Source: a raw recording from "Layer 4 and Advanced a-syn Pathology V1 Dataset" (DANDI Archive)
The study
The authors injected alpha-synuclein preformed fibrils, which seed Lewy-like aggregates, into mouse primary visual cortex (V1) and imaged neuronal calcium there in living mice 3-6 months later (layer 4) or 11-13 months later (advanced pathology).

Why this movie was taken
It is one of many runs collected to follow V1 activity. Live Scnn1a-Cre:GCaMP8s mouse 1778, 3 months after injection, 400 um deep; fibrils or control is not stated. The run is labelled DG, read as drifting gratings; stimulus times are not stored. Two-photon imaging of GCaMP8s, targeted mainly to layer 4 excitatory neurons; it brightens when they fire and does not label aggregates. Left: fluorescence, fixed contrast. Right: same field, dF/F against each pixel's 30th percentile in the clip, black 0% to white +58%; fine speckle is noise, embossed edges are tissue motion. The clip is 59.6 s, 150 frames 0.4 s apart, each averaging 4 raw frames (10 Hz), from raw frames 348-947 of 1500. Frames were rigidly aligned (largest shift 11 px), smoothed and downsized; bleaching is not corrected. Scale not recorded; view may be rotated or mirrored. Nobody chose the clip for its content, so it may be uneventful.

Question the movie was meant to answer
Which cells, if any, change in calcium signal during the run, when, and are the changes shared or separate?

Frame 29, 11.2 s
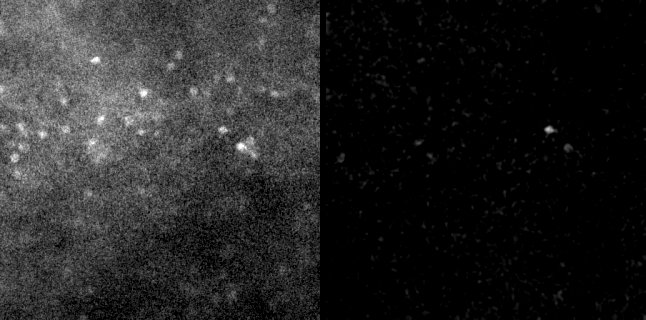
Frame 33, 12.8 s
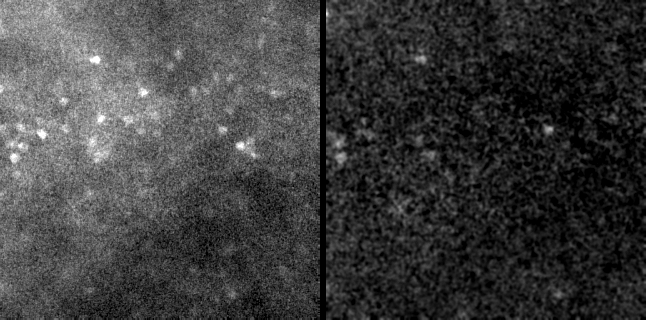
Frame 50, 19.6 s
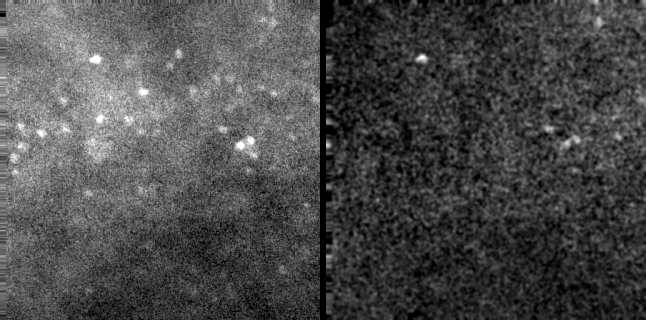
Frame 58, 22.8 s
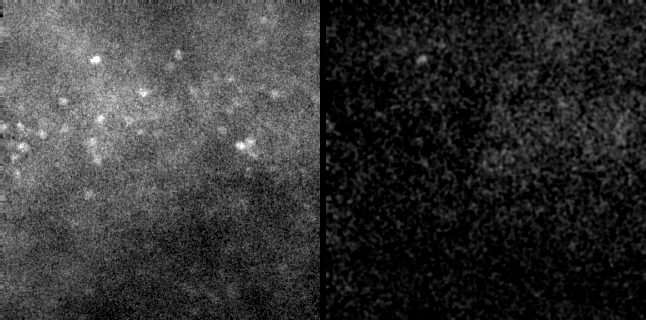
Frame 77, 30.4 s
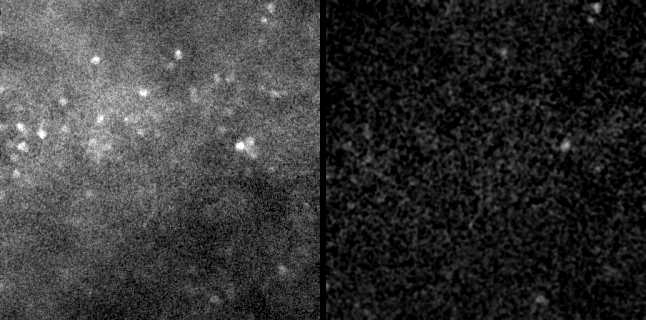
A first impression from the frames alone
One faint corner cell brightens at the same phase of most 4 s cycles while the cells around it do not. Seen: brief flares at 10.4, 14.4, 18.4, 26.4, 30.4, 34.4, 38.4, 42.4, 46.4 and 50.4 s, often with its neighbour, shortly before the field haze falls. A flare is missing from the list near 22.4 s, just after the largest brain movement. Known: layer 4 cells tuned to one grating direction should respond on only some trials. Inference: a cell answering most cycles would be broadly tuned, or driven by stimulus onset, offset or screen luminance. It could also be a process or bouton cluster rather than a soma. Its timing is far more regular than that of the bright somata. A stimulus-locked tissue movement that brings it into focus once per cycle is the main rival.

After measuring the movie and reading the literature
Faint spot flashes with most four-second cycles
In one mouse visual cortex recording, a small faint spot brightened at the same moment in 13 of 15 four-second cycles, most likely an ordinary response to the visual stimulus, although stimulus times are not stored and a small focus change cannot be wholly excluded.

What is not tested comes first. Stimulus times, blank trials, a static marker and 900 of the 1,500 raw frames are missing, so neither stimulus drive nor direction tuning can be shown directly.

The observation itself is sound. A small faint spot at the top right (x264,y20) brightens over about two frames and fades over the next two, with a period of exactly 10 frames, 4.0 s. Its peak falls in the same three-frame window in 13 of 15 cycles; the exceptions are the gap near 22.4 s, where a small rise comes early during the largest movement, and a cycle near 41 s. Its repeatability, 0.79, exceeds the largest of 2,000 field-wide shuffles (0.54) and vanishes at other cycle lengths. Two flares lie outside the listed range, at 6.4 and 58.4 s.

The claim that its neighbours stay out is only partly right. An adjacent partner follows in 10 of 15 cycles, another spot does weakly, and 9 of 169 spots rise at this phase while 3 fall.

The likely clock is the stimulus trial. The 10-frame cycle is present in all five grating runs, from three mice, and absent in the one spontaneous run, from another mouse. Since averaging, alignment and contrast were handled alike there, processing does not account for it, although 0.4 s bins could in principle alias a faster rhythm.

The evidence against must be weighed. Components shared with distant spots carry much of the rhythm: removing five lowers coherence from 0.73 to 0.33. Common stimulus drive predicts this, but so would common movement. The ring used for subtraction carries part of the cycle as well; without subtraction the repeatability is 0.60. The spot's lag is shared by 5 of 18 locked spots in the same mouse at another depth, by none of 33 a month later, and by 3 of 126 in two other mice. Against movement, alignment shifts do not follow the cycle, still cycles give the same flare, and its centroid is fixed; regression on shift, sharpness and haze leaves 0.68. A small axial focus change remains possible, at about 10%. A haze leak is unlikely, since the raw spot rises while its ring does not.

Broad tuning, offset drive, and soma against process stay open. It is smaller than the brighter spots, and its amplitude varies between cycles.

The nearest opened paper, PMC7092962, already reports that about 90% of layer 4 neurons respond to gratings, with modest selectivity. Two other mice here each hold two spots that are more regular. I found no source paper. This is one more example of a known response, with no testable link to alpha-synuclein.

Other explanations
1. Stimulus-locked tissue movement or focus change (about 10%). Against: applied alignment shifts do not follow the cycle (coherence 0.10, 0.13) or C1 (r 0.11, 0.02); flare unchanged in six still cycles; risers outnumber fallers 9 to 3. For: no static marker; 3 spots do fall at that phase; bright-phase radius is slightly larger (2.43 against 2.22 px); and the shared components of a check could be movement. The axial direction is not directly measured.
2. Haze or screen-light leak, or surround subtraction making a false flare (about 2%). Against: the unsubtracted spot rises while its ring does not, LOO 0.60 unsubtracted; haze scales with local brightness, unlike a uniform leak. For: the ring itself carries the cycle (LOO 0.39, 10 of 15 cycles), so some of the 0.79 comes from subtracting a falling ring.
3. Noise or picking one spot of many (<1%): field-wide null, a check.
Within the main reading: C1 and C2 as one cell (about 25%; residual correlation 0.33, but trial amplitudes 0.17 and C2 skips cycles where C1 responds); a process or bouton cluster rather than a soma (about 40%; small size, scale unknown).

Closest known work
Nearest: PMC7092962 (opened in passages). Same: two-photon imaging of drifting-grating responses in mouse V1 by depth; about 90% of layer 4 neurons respond, mean OSI 0.32, weakest direction about 24% of peak. Differs: OGB-1, about 0.8 Hz, known stimuli, no fibril study. Left as new: nothing beyond one more example.
PMC6971207 (opened in passages): layer 4 grating responses in Scnn1a-Cre mice by endoscope. Same cell class; asks about familiarity.
PMC8918919 (opened in passages): LGN boutons in layer 4 have low orientation selectivity; relevant only if C1 is a bouton cluster. Labelled axons there.
PMC8643497 (opened in passages): fibril-seeded mice, layer 2/3 somatosensory cortex, raised activity. Different area, layer and stimulus.
PMC7318612 (search abstract only): axial motion artefacts in imaging behaving mice; the main rival.

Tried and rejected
- Lower-right faint cell (x282,y268) as the subject: coherence 0.43 and a slow trend.
- A window test gave 15 of 15 cycles for C1 but also for three other spots, because the window was taken from the mean; replaced by LOO with a field-wide null.
- My first draft called 13 against 14 of 15 a coding difference; it depends on the centre pixel.
- Two response classes (early, late): phases in other runs do not split cleanly.
- Processing as the source: 4-frame averaging, alignment, fixed contrast and the clip's baseline apply equally to the spontaneous run, which shows no 10-frame cycle, so they do not create it. The dF/F baseline was not used in my traces. Averaging limits timing to 0.4 s and could in principle alias a faster rhythm, which one spontaneous control argues against but does not exclude. Only 600 of 1,500 raw frames are seen, so persistence over the run is untested.
- Fibril effect: injection not stated, not testable.

